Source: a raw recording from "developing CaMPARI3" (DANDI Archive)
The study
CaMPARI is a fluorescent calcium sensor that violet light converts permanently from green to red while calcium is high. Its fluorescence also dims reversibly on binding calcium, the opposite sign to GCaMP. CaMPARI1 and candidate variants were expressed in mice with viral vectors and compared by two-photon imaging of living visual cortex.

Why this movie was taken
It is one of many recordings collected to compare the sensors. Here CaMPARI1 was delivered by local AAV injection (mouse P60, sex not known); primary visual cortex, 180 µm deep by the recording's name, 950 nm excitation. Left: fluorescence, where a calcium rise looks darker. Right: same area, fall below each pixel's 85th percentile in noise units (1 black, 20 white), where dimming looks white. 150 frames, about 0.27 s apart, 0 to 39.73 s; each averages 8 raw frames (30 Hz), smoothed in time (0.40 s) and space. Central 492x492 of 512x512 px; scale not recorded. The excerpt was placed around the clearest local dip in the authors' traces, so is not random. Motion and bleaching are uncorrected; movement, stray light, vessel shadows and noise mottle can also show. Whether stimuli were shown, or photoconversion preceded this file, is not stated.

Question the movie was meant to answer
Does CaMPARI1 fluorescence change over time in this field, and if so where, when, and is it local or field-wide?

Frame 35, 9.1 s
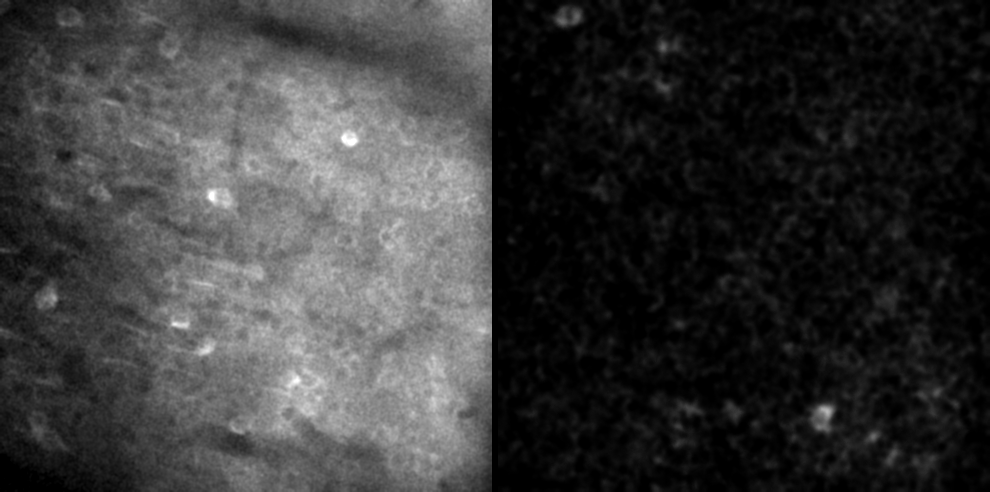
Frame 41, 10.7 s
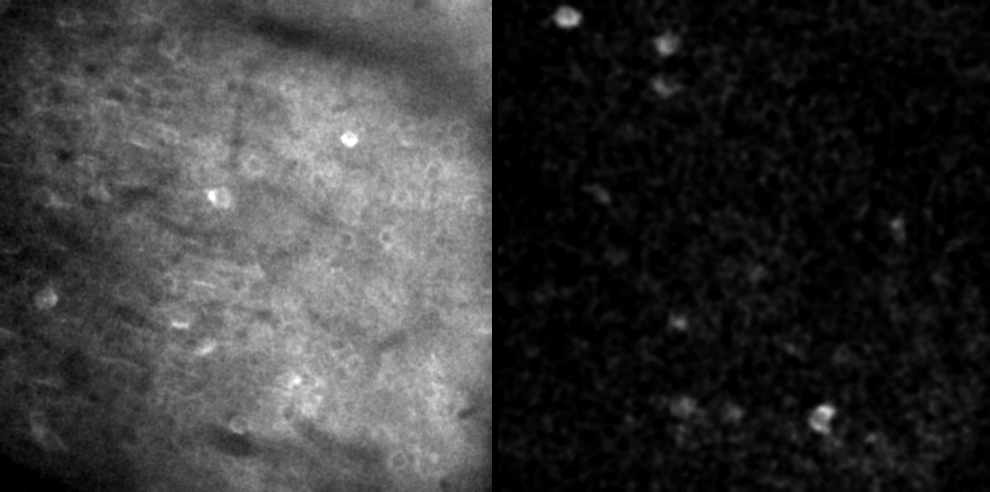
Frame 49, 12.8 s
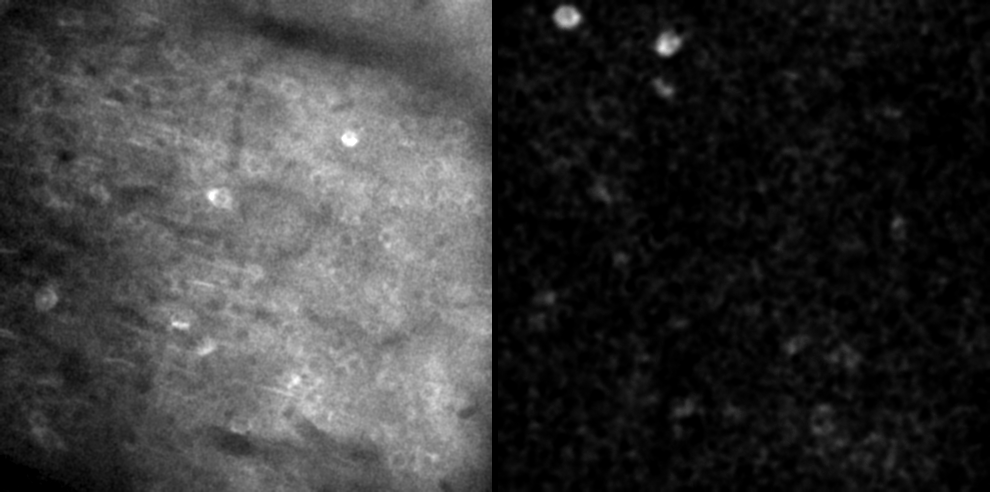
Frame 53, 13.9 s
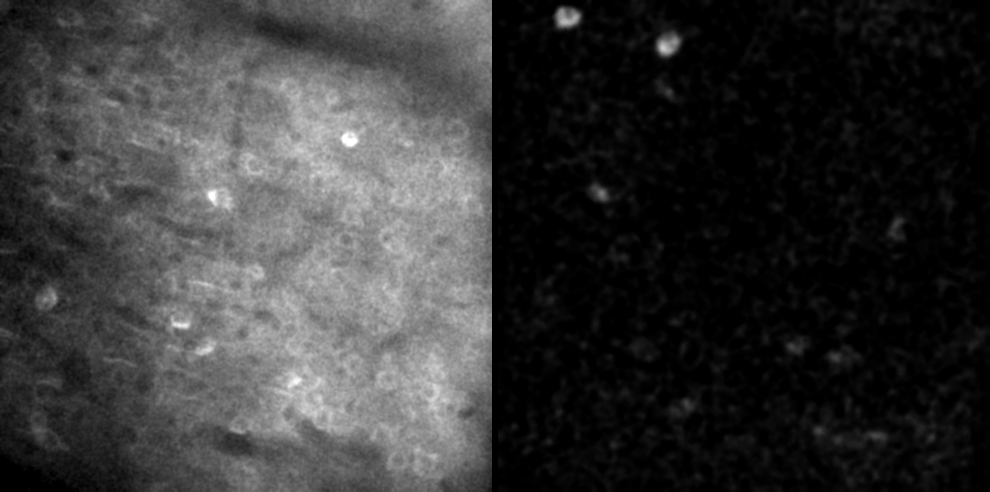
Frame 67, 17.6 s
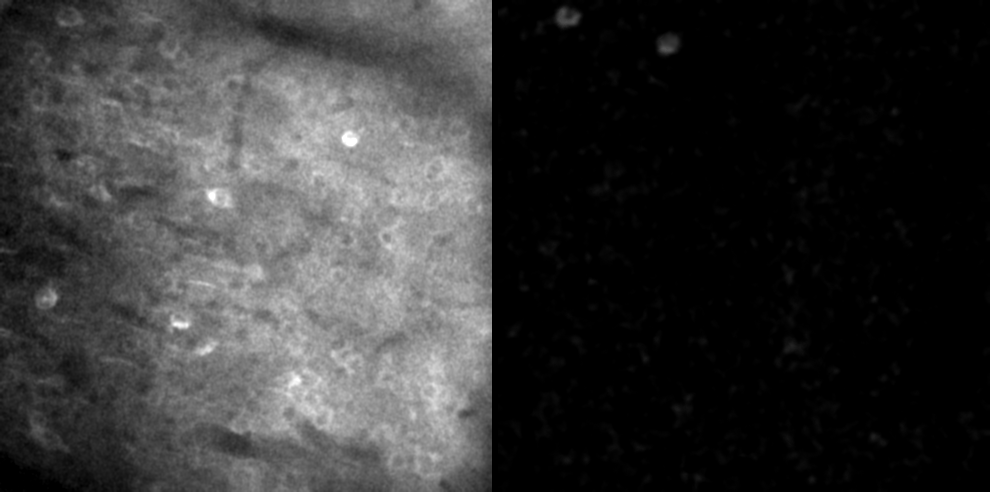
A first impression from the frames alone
One soma recovers in under a second while two others hold a plateau for several seconds. In the first bout the lower soma goes from clear CaMPARI1 dimming at about 12.0 s to a faint ring by 12.8 s. The second upper soma stays strongly dimmed until about 15.7 s and then drops sharply by 17.1 s. The notes use slow calcium release by the sensor to explain the long tails, but the same sensor in the same field can evidently recover fast. A hold followed by a steep fall is also not the shape expected from a single slow unbinding step. Inference: calcium stays high in the upper cells after the shared drive eases, through continued firing, slow extrusion or a saturated sensor. The lower soma's smaller peak loss (about 19% against more than 25% in the top-edge cell) leaves saturation open.

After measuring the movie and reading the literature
Neighbouring brain cells recover at different times
In one of three shared bursts of activity, one neuron's calcium signal began to recover about five seconds before those of two others; its apparent under-a-second recovery came from the display, as half recovery really took two to three seconds.

What could not be tested comes first: spikes, stimulus times and the unaveraged 30 Hz recording are not available, so the cause of the difference between these cells is inferred. The tests that could be run were on timing, robustness and rival models.

The first reader saw a lower neuron recover in under a second while two upper neurons held for several seconds. The difference in timing is real; the speed is not. The lower soma peaks at 9.9-10.1 s, two seconds before the frames cited, and takes 2.4-3.2 s to recover by half. The sudden drop comes from a non-linear display: noise units fall 9.2 to 6.4 while grey falls 73 to 39. The second upper soma holds from 12.3 to 15.7 s and then falls; the top soma partly recovers and dips slightly again. Recovery starts at 10.4-10.9 s in the lower soma and 15.7-16.3 s in the second upper one across eight measurement variants; the top soma agrees in seven of eight, the exception being no neuropil subtraction.

The count is small: two held cells and one early cell in one of three bouts. The held cells recover by 3.7-4.5 s after onset in the next two bouts and the lower cell hardly responds in them. In other movies, early and late recovery in one bout appears in 1 of 5, and which one depends on the threshold.

A model with one sensor and a separate end of calcium input per cell fits best with a release constant of 3.4 s, the purified sensor's value, and ends of about 9, 12.5, 16 and 16 s. So the reader's main inference, longer calcium input to the upper cells, is favoured, but the claim that the sensor itself recovers fast is not established. Saturation fits only slightly worse when its ceiling is free (0.87-0.89 against 0.71-0.73%) and worse when held to each cell's own maximum; it fails for the top cell, which later dims further, but stays open for the second upper cell. Local rates and brief events faster than 3.4 s speak against a fixed constant. Sideways movement is under 0.3 px.

Dimming follows a 12 s cycle from recording start over six recordings, suggesting a timed stimulus as in earlier similar work. Neurons that differ in tuning, adaptation and how long they fire are ordinary (established knowledge). No CaMPARI3 paper was found. A modest, mostly ordinary result.

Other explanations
1. Sub-second recovery of the lower soma: rejected; half time 2.4-3.2 s.
2. Slow sensor release with a common input end: alone it is a poor account of the 4 cells (single-exponential constants in bout 1 were 2.4, 4.8, 8.8 and 13.8 s; rms 0.77-1.44%). It does shape every tail. About 5% alone.
3. Saturated sensor plus slow release after a common end at 12 s: about 15%. Free ceilings fit at 0.87-0.89%; with each ceiling at least that cell's own maximum the fit worsens to 0.97-1.09%, against 0.71-0.73% for different input ends, a modest margin. The top cell's plateau (13.9%) lies below its later loss (19.0%), so ceiling saturation does not explain it; the second upper cell (14.1 against 15.6%) remains open.
4. Slow calcium extrusion in the held cells: about 10%; does not predict their faster recovery in bouts 2-3 or the top cell's second dip, which is small (1.2%).
5. Focus shift or movement: about 5%. Drift <0.3 px; 3 of 3 close neighbours of the lower soma lose 2-4% in bout 1; surround pattern correlation stays 0.84-0.91 through the bouts. Two more distant rings (398,460 and 425,462) do lose 10-12% at 10 s and recover early, which may be similar activity or a regional effect. Axial shift was not measured directly.
6. Neuropil or blood-flow dimming: explains the 4-6% field-wide part. Order of recovery survives subtraction 0, 0.7 and 1, except that top and third upper coincide near 13 s at 0.
7. Processing: 8-frame averaging and 0.40 s smoothing blur fast changes but cannot create a 5 s difference; the excerpt was chosen for a clear dip, so frequency cannot be inferred; the right panel's 85th-percentile, noise scaling and gamma did create the apparent sudden drop.

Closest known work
Nearest: PMC9871923 (opened, passages): CaMPARI1 dimming in mouse V1, 950 nm, 30 Hz, gratings 4 s then 4 or 8 s grey, light anaesthesia. Same sensor and preparation; passages read report amplitude and tuning, not recovery per cell.
PMC6202339 (opened, passages): purified CaMPARI1 koff 0.29 per s and slow unbinding in neurons, which matches the best common constant here (3.4 s); no within-field comparison of recovery in V1.
PMC4537103 (opened, passages): late V1 depolarisation of about 2 s after a brief flash in awake mice; differs in stimulus, state and dye, and was not evident for flashes over 200 ms, so it is a weak match to 4 s gratings.
PMC4338011 (abstract only): isoflurane and V1 ensembles.
Left as new: only a per-cell description of recovery timing in this field; no new mechanism.

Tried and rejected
My first version claimed the sensor recovers with a constant of 1-1.5 s, faster than purified; withdrawn, because the common-constant fit chose 3.4 s, the inversion is sensitive to subtraction, and at 1-1.5 s the third upper soma also gave negative input (-1.1 to -3.0 at 9-19 s).
The fitted 'hold' gives mixed support: bout 1 hold was 4.25 s for the top, 2.75 s third upper, 1.5 s lower, but only 0.25 s for the second upper because its fit started at its 15.5 s peak; it is not used as evidence.
Amplitude-matched decay (8 to 4%): lower 1.1 s, third upper 1.3-3.5 s, top 2.9 s, second upper 3.2 s, but the two held cells did not reach 4% in bout 1, so the match is across bouts.
Brief events in rec_15977341 halve in 1.3 s (6.3 and 11.9%), faster than the 2.4 s expected from 3.4 s: against a fixed 3.4 s constant, though under neuropil subtraction.
An 8 s cycle, as 9,640 frames would suggest for 40 published trials: not supported (p about 0.95); the mismatch with a 12 s cycle is unexplained. One script failed for a missing module and was redone.

